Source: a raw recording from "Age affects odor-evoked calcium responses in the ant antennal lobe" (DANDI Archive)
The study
The authors image odour-evoked calcium in the antennal lobe of living clonal raider ants (Ooceraea biroi) and compare young, nurse-like workers (about two weeks old) with older, forager-like workers (about two months old). Ants receive five general odorants, two alarm pheromones or paraffin oil solvent; odours are at 3% or 48%.

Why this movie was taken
It is one recording of many, here a 61-day-old worker given 3% 4-methyl-3-heptanol, an alarm pheromone, triggered from 2.4 to 7.4 s. The same ant has another recording with this odour and one with propionic acid. GCaMP6s in Orco-positive olfactory sensory axons brightens when calcium rises. Right antennal lobe; up is lateral, right is anterior, though the picture may be rotated or mirrored. Top row: mean of 4 planes 25-70 µm deep; bottom: 4 planes 85-130 µm deep. Left: fluorescence, contrast set separately for each row. Right: dF/F against the first 3 volumes (dark grey none, brighter a rise, black a fall). 40 volumes, 1.21 s apart, 0 to 47.18 s; 0.385 µm per pixel. Only 8 of 33 planes are used, so some glomeruli are missed. Planes were aligned in x and y only; depth shifts can give flicker or mottling, and bleaching slow dimming.

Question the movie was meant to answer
Does calcium in the sensory axons change around the odour pulse, and if so where and when?

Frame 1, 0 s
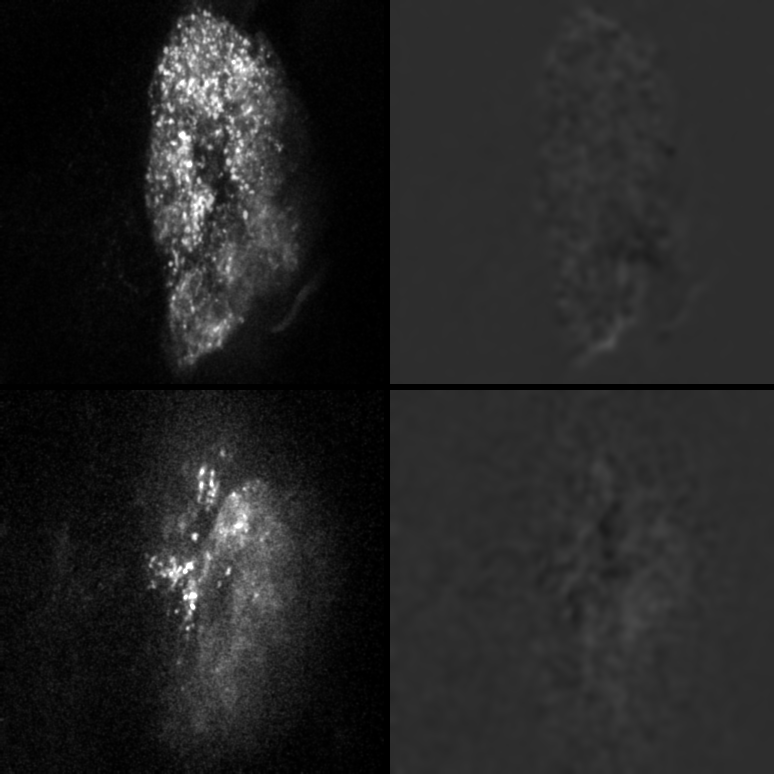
The clonal raider ant's antennal lobe is resting here, before any odour arrives. Its input comes from olfactory sensory neurons in the antenna, each type tuned by an odorant receptor that works with the co-receptor Orco. Their axons sort by receptor type into glomeruli, where they excite projection neurons and local interneurons. GCaMP6s is in the Orco-positive axons only, so the signal reports calcium in the sensory input, which normally rises as spikes open calcium channels at the terminals and drive transmitter release. In other recordings from this species, alarm pheromones activate only a few glomeruli; the test here is whether 4-methyl-3-heptanol does so in an older, forager-like worker.

The axon terminals fill the superficial lobe densely around a dimmer core, while deeper the label is patchier and hazier, partly because tissue scatters light. The bright specks are probably axonal varicosities or stored indicator; their brightness reflects GCaMP amount as well as calcium, so they do not mark active glomeruli. dF/F is nearly flat in both depths, as expected for a volume that belongs to its own baseline. The thin bright line along the lobe's medial edge follows a boundary, which suggests slight tissue movement rather than calcium entry.

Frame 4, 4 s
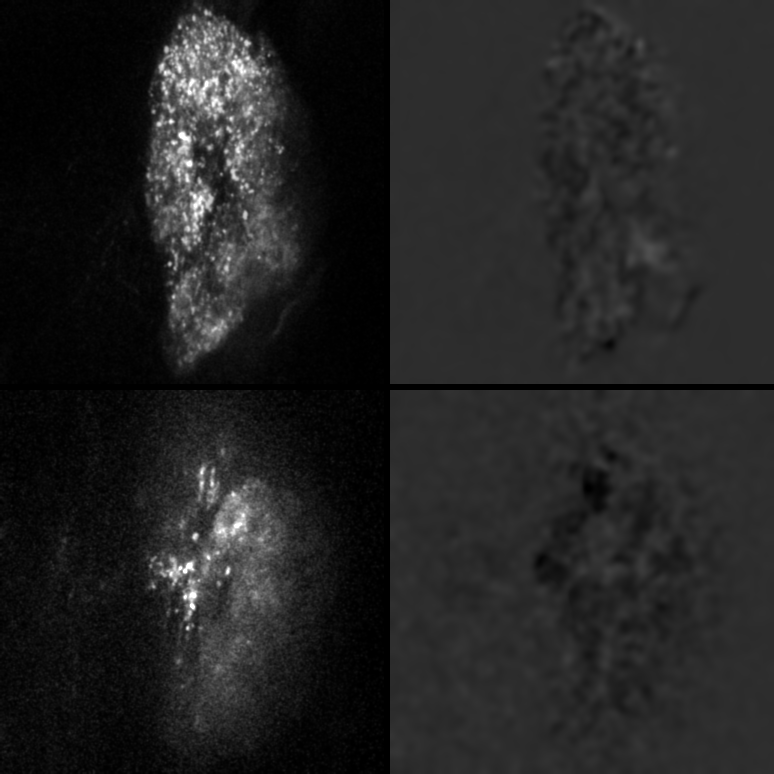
The sensory axons offer one candidate odour response about one second after the trigger. A patch of terminals on the anteromedial side of the superficial lobe, about 12 µm across and so perhaps one glomerulus, is roughly a quarter to a third brighter at 2.4 and 3.6 s than in the two volumes before the odour. The third baseline volume already contains this rise, which makes the patch look darker than baseline beforehand and understates the change. The onset is very early, since odour has to reach the antenna and GCaMP6s takes time to brighten. In the same volume the lobe's medial edge flips from bright to dark, the strand outside the lobe dims and new specks appear inside the patch. Tissue shifting in depth could therefore produce the rise as well as calcium entry.

The deeper axons instead lose signal over their brightest clusters of specks, by about a fifth in the lateral cluster, while the superficial lobe turns mottled and slightly darker. Presynaptic inhibition could lower terminal calcium, but the deep specks also change shape, so a small depth shift is more likely. This supports the earlier reading of the edge as movement.

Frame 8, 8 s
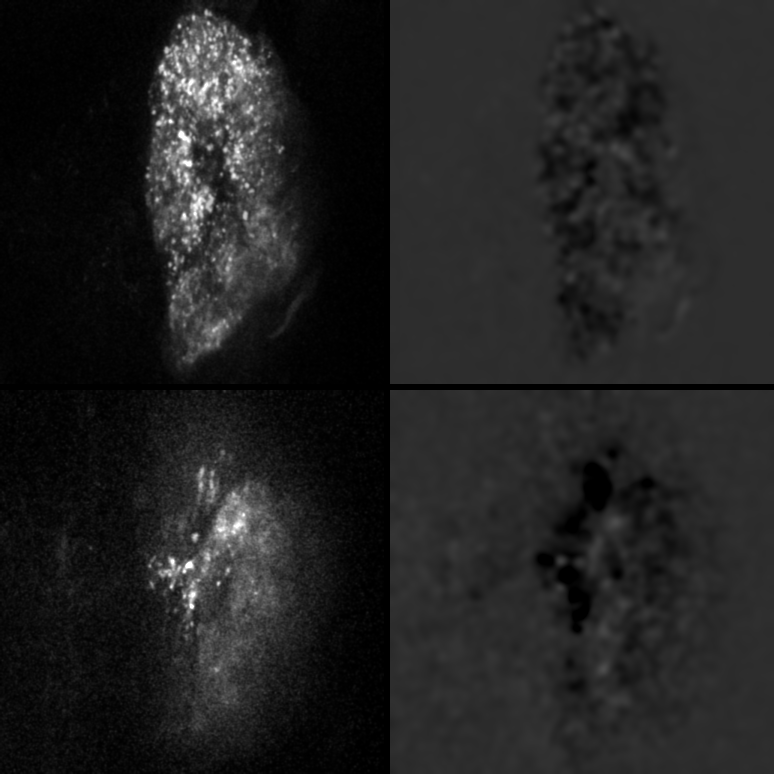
The sensory axons still show no convincing response to 4-methyl-3-heptanol, although the odour trigger has now come and gone. The anteromedial patch of terminals peaks at about 5 s, some 30-40% above its level before the odour, halves one volume later and is only about 10% up by 8 s. Receptor adaptation or presynaptic inhibition could cut a real response short like this. It fades one volume before the lobe's medial edge turns from dark to bright-rimmed at 7 s, so patch and edge are not strictly locked and a brief calcium rise remains possible. With its very early onset and the lobe shifting around it, a spontaneous event or movement fits as well.

The deep axon clusters lost signal, almost recovered at about 5 s, then fell much further by 8 s. Calcium inhibition that follows the odour should not lift mid-pulse, so tissue moving in depth explains this better. A weak rise in the deep tissue beside these clusters, from about 6 s, could be a small input response, but is probably neighbouring tissue shifting into the plane. The superficial terminals meanwhile dim broadly, probably through bleaching and movement.

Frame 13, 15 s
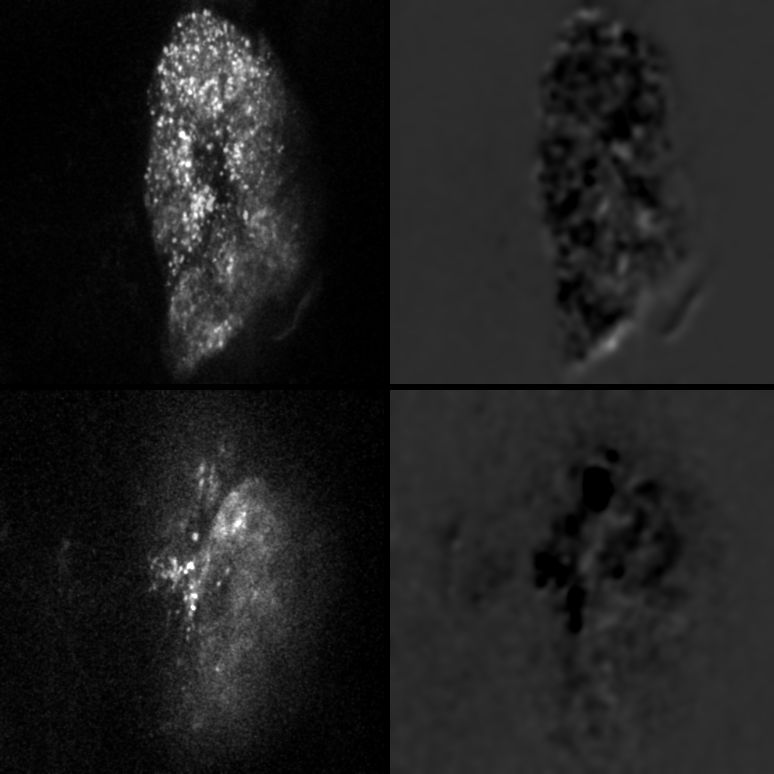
The sensory axons show no delayed response in the roughly seven seconds after the odour trigger ended. The terminals at and just lateral to the early anteromedial patch brighten by about a fifth at 10 s, lose this a volume later, partly regain it at 12 s and lose it again. Firing that outlasts the odour would more likely hold or decay smoothly, so this flicker is weak evidence for a lasting input. It also shows that the candidate site changes from volume to volume without odour being triggered.

The strongest rise, at 15 s, is a thin strip along the lobe's anteromedial border. The separate fibre-like strand beside it gains a paired bright and dark edge at the same time, so the tissue has probably shifted, as it did earlier; active terminals should fill a glomerulus instead.

The deep axon clusters stay well below baseline, and the weak rise beside them peaks medially around 12 s, then fades. A depth shift explains this best, although suppressed terminal calcium cannot be excluded. The superficial terminals darken further, unevenly, which bleaching alone would not produce.

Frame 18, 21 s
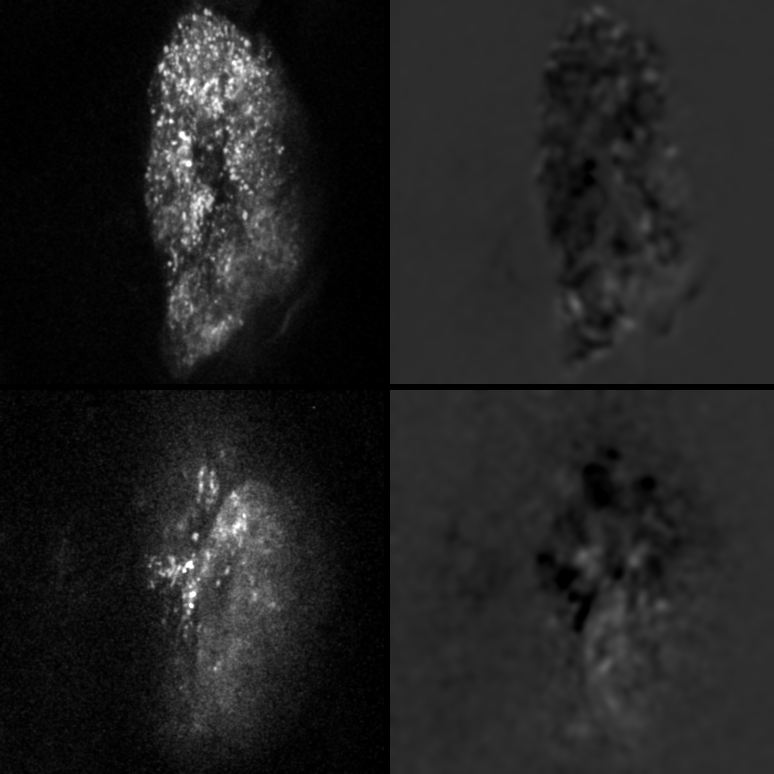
The sensory axons still show no activity that can be tied to the alarm pheromone, now more than 13 s after the trigger ended. The early anteromedial patch brightens again from 17 to 21 s, to some 13-21% above its level before the odour, while most superficial terminals stay dimmer. Spontaneous firing could do this, but the border beside it is changing too, so terminals shifting into focus fit at least as well.

The deep axon clusters partly recover at 16 s, the lateral one rising from about 40% to 13% below its starting level, then lose signal again by 19 s and partly recover at 21 s. The superficial terminals lighten at 16 s and 21 s too. The bright strip on the anteromedial border collapses at 16 s, returns at 17-19 s and vanishes at 21 s. Such joint swings across depths and borders fit the lobe moving in and out of the planes, perhaps driven by muscle or haemolymph movements, better than synaptic inhibition.

The deep medial tissue brightens weakly and diffusely from 18 s and stays up. Late spontaneous input is possible, but the rise begins as the neighbouring clusters darken and new specks appear there, so other axons have probably moved into view. Bleaching cannot explain the reversible dimming.

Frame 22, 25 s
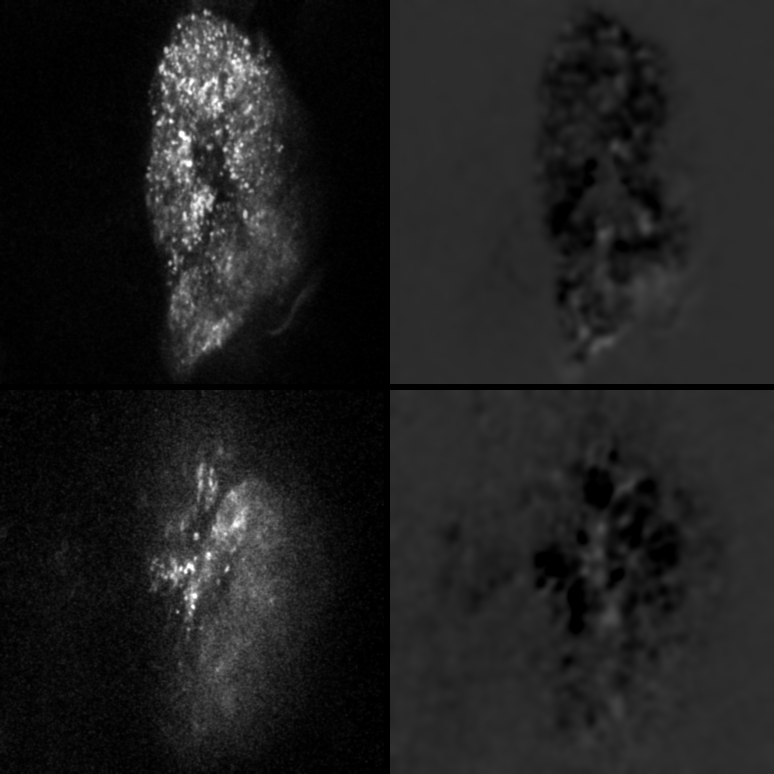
The sensory axons still give no sign of odour-driven activity, nearly 18 s after the trigger ended. The weak rise in the deep medial tissue lasts until 24 s, then is mostly gone one volume later, just as the deep clusters darken sharply and the loss spreads into the anterior tissue. GCaMP6s can fall within a second or two, so the end of a late spontaneous input is possible. However, simultaneous loss from so many separate clusters fits another depth shift better, and supports my reading that the medial rise came from other axons moving into view.

The superficial lobe moves too: the bright strip on its medial border returns at 22-23 s, vanishes at 24 s and partly reappears at 25 s, while the neighbouring fibre strand sharpens. A dark band cuts across the medial half of the lobe from 24 s. Inhibition of some terminals could contribute, but would not explain the changing border and strand.

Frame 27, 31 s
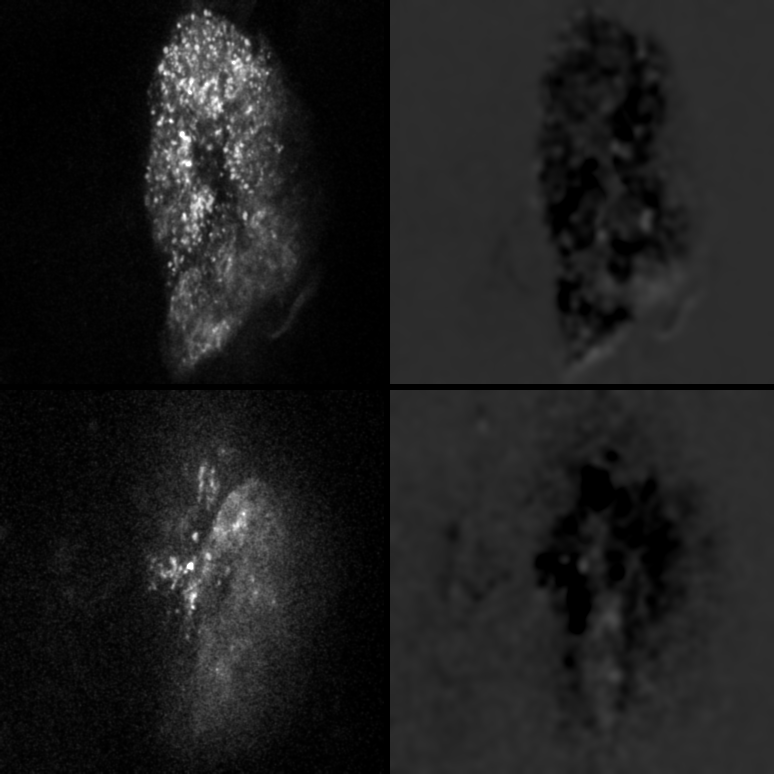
The sensory axons still show nothing that follows the odour, now almost 24 s after the trigger ended, and the lobe seems to keep moving through the planes. The deep lateral cluster partly regains its signal at 27-28 s, loses it at 29 s, regains some at 30 s and loses it again at 31 s. The anterior superficial terminals are also darkest at 29 and 31 s. Shared one-volume swings suit movement, probably muscle or haemolymph, better than inhibition of particular glomeruli.

The deep anterior tissue behaves differently: it darkens from 28 s and does not recover with the cluster at 30 s. A slow net drift in depth, with some bleaching, is my best guess, though falling resting calcium cannot be excluded. The weak deep medial rise reappears by 28 s, fades at 30 s and returns at 31 s, which fits axons shifting into view better than sustained firing. A faint glow at the superficial anteromedial margin reaches the neighbouring strand, so it is not confined to a glomerulus.

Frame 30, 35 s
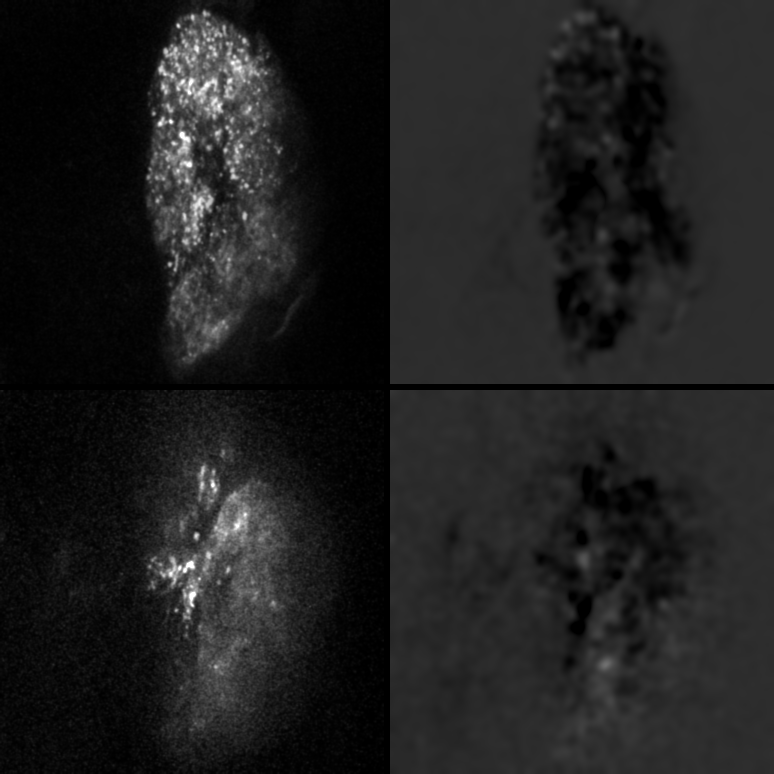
The sensory axons still show no odour-linked activity, 28 s after the trigger ended; instead, the deep lobe partly returns toward baseline. The deep clusters regain about half of their lost signal in steps, the lateral one with a small setback at 34 s, and the deep anterior tissue lightens less, with them. Some of the recent loss was therefore reversible, which fits movement in depth, while the remainder may reflect net drift, bleaching or lower resting calcium.

The superficial terminals do not follow. Taken together they reach their dimmest so far at 34 s, about 17% down. The lateral tip lightens slightly at 33 s, darkens at 34 s and lightens again, while the anterior side stays dark and its medial part darkens further. The anteromedial glow and border strip fade by 34 s, so the lobe may be tilting as well as shifting. Local falls in resting calcium remain possible.

The weak deep medial rise persists, strongest at 35 s over one speck already visible at 31 s. This is probably an axonal varicosity coming into better focus, though spontaneous firing cannot be excluded.

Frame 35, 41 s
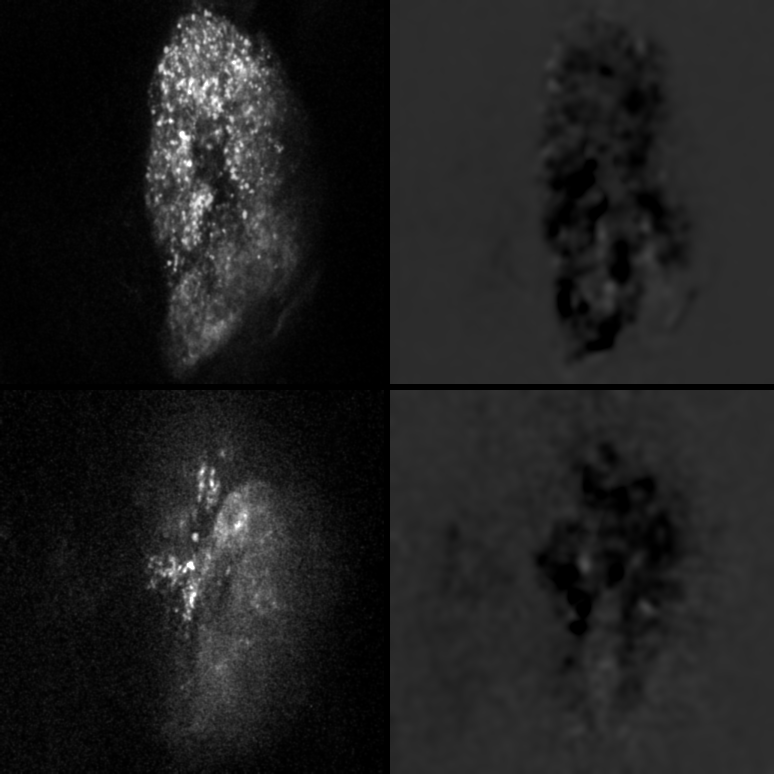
The sensory axons still show no odour-linked activity, about 34 s after the trigger ended, yet the early anteromedial patch returns. At 39 s it jumps within one volume from about 14% below to 21% above its level before the odour, while terminals around it stay dim; relative to them it is as bright as during the pulse. The specks inside it resemble those seen at 2.4-5 s more than those at rest, and the lobe's medial border is dark as it was then. The same tissue has probably come back into the planes, though spontaneous firing is possible. Either way, the patch can reach its early brightness without odour.

At 36 s the deep lateral cluster recovers to about 14% below its starting level just as the weak medial rise disappears. By 39-40 s this reverses: the medial rise and its speck return while the lateral and posterior clusters darken, and by 41 s the rise has weakened again. Such opposite swings suggest that one set of axons leaves focus as another enters. A second deep speck brightens at 40 s directly against the darkened posterior cluster and fades a volume later, as displaced varicosities would.

The superficial terminals on the lateral and anterolateral sides lighten overall, while a posterior band at mid-lobe darkens from 38 s. Tilting is my best guess; local falls in resting calcium cannot be excluded.

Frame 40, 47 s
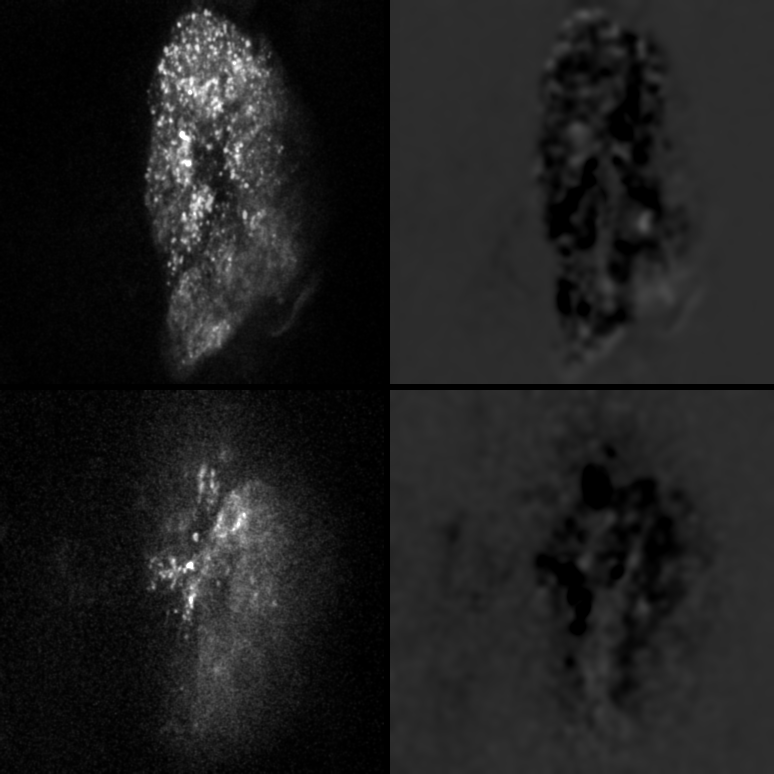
The sensory axons end the recording without a convincing response to 4-methyl-3-heptanol, almost 40 s after the trigger ended. The early anteromedial patch is up again at 44-45 s, then dims at 46-47 s just as a small spot of terminals about 9 µm lateral to it brightens. Spontaneous firing in two neighbouring glomeruli is possible, but the border strip and neighbouring strand sharpen with the spot, so one set of terminals has probably left focus as another entered. Because the patch itself brightens so long after the odour, its early rise is weaker still as evidence of a response.

The border strip appears at 44 s, nearly vanishes at 45 s and returns at 46 s, while the anterolateral terminals darken again, undoing their earlier lightening. The deep medial rise peaks at 46 s and weakens at 47 s, with the lateral cluster staying dark. Movement explains these mixed changes better than inhibition.

A weak response, or one in glomeruli outside these planes, could have been missed, so this trial does not show that the ant failed to detect the pheromone.

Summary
Olfactory sensory axons carry odour signals from the antenna into antennal lobe glomeruli, sorted by receptor type. When they fire, calcium should enter their terminals and brighten GCaMP6s. Here the terminals were near baseline at 0 s. An anteromedial patch in the superficial lobe, about 12 µm across, brightened by roughly a quarter to 40% from 2.4 to 5 s and had mostly faded by 8 s. The same site brightened again at 10 s, 17-21 s, 27 s, 39 s and 44-45 s. At 39 s it was as bright, relative to its surroundings, as during the pulse. The deep axon clusters lost signal from about 4 s, recovered at 5 s and fell strongly by 8 s. They partly recovered at 16 s and 35-36 s and were dim again at 25 and 47 s, when the lateral cluster was about a third below its start. A weak deep medial rise came and went, sometimes opposite to these clusters. The lobe's border and a nearby strand changed with many of these swings, so the lobe probably moved through the planes, with slow bleaching underneath. Suppressed terminal calcium remains a less likely contributor.

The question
This movie answers the question only partly. The sensory axons show no convincing calcium rise tied to the pulse of 4-methyl-3-heptanol in the sampled planes. The timed candidate, the anteromedial patch at 2.4-5 s, is the largest compact rise inside the superficial lobe during the pulse, but it begins almost with the trigger, together with a shift of the border, and returns long after the odour. In the same ant's other recording with this odour, only a one-volume rise at about 5 s appears, some 5 µm away, and propionic acid produces none at this site. A younger ant given solvent alone also shows a deep local rise of about 50% within seconds of the trigger, so a local rise near the pulse is not proof of an odour response. The deep clusters' recovery near 5 s and repeated later losses argue against odour-driven inhibition. Movement, 3% odour and the unused planes could all hide a small response. Antennae of this species do respond electrically to this compound (PMC9941220), so the ant may well have detected it.

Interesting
1. The lobe seems to shift reversibly within one or a few volumes, perhaps through muscle contraction or haemolymph flow. I am fairly sure of movement but not of its cause. A calcium-insensitive red label, imaged with video of the antennae and mouthparts, would test both.

2. One anteromedial site brightened during the pulse and repeatedly afterwards, while a spot about 9 µm away brightened at 46-47 s as it dimmed. Tissue moving in depth is my best guess; spontaneous firing of one or two glomeruli, or a weak response on top of movement, is possible. Repeated odour, solvent and no-odour trials, with three-dimensional alignment and a longer baseline, would separate these.

3. A fibre-like strand lies outside the anteromedial border. It could be a stray Orco-positive axon bundle or an autofluorescent trachea. I am sure it is there, but not what it is. Orco and GFP antibody staining, and imaging of ants without GCaMP, would distinguish these.

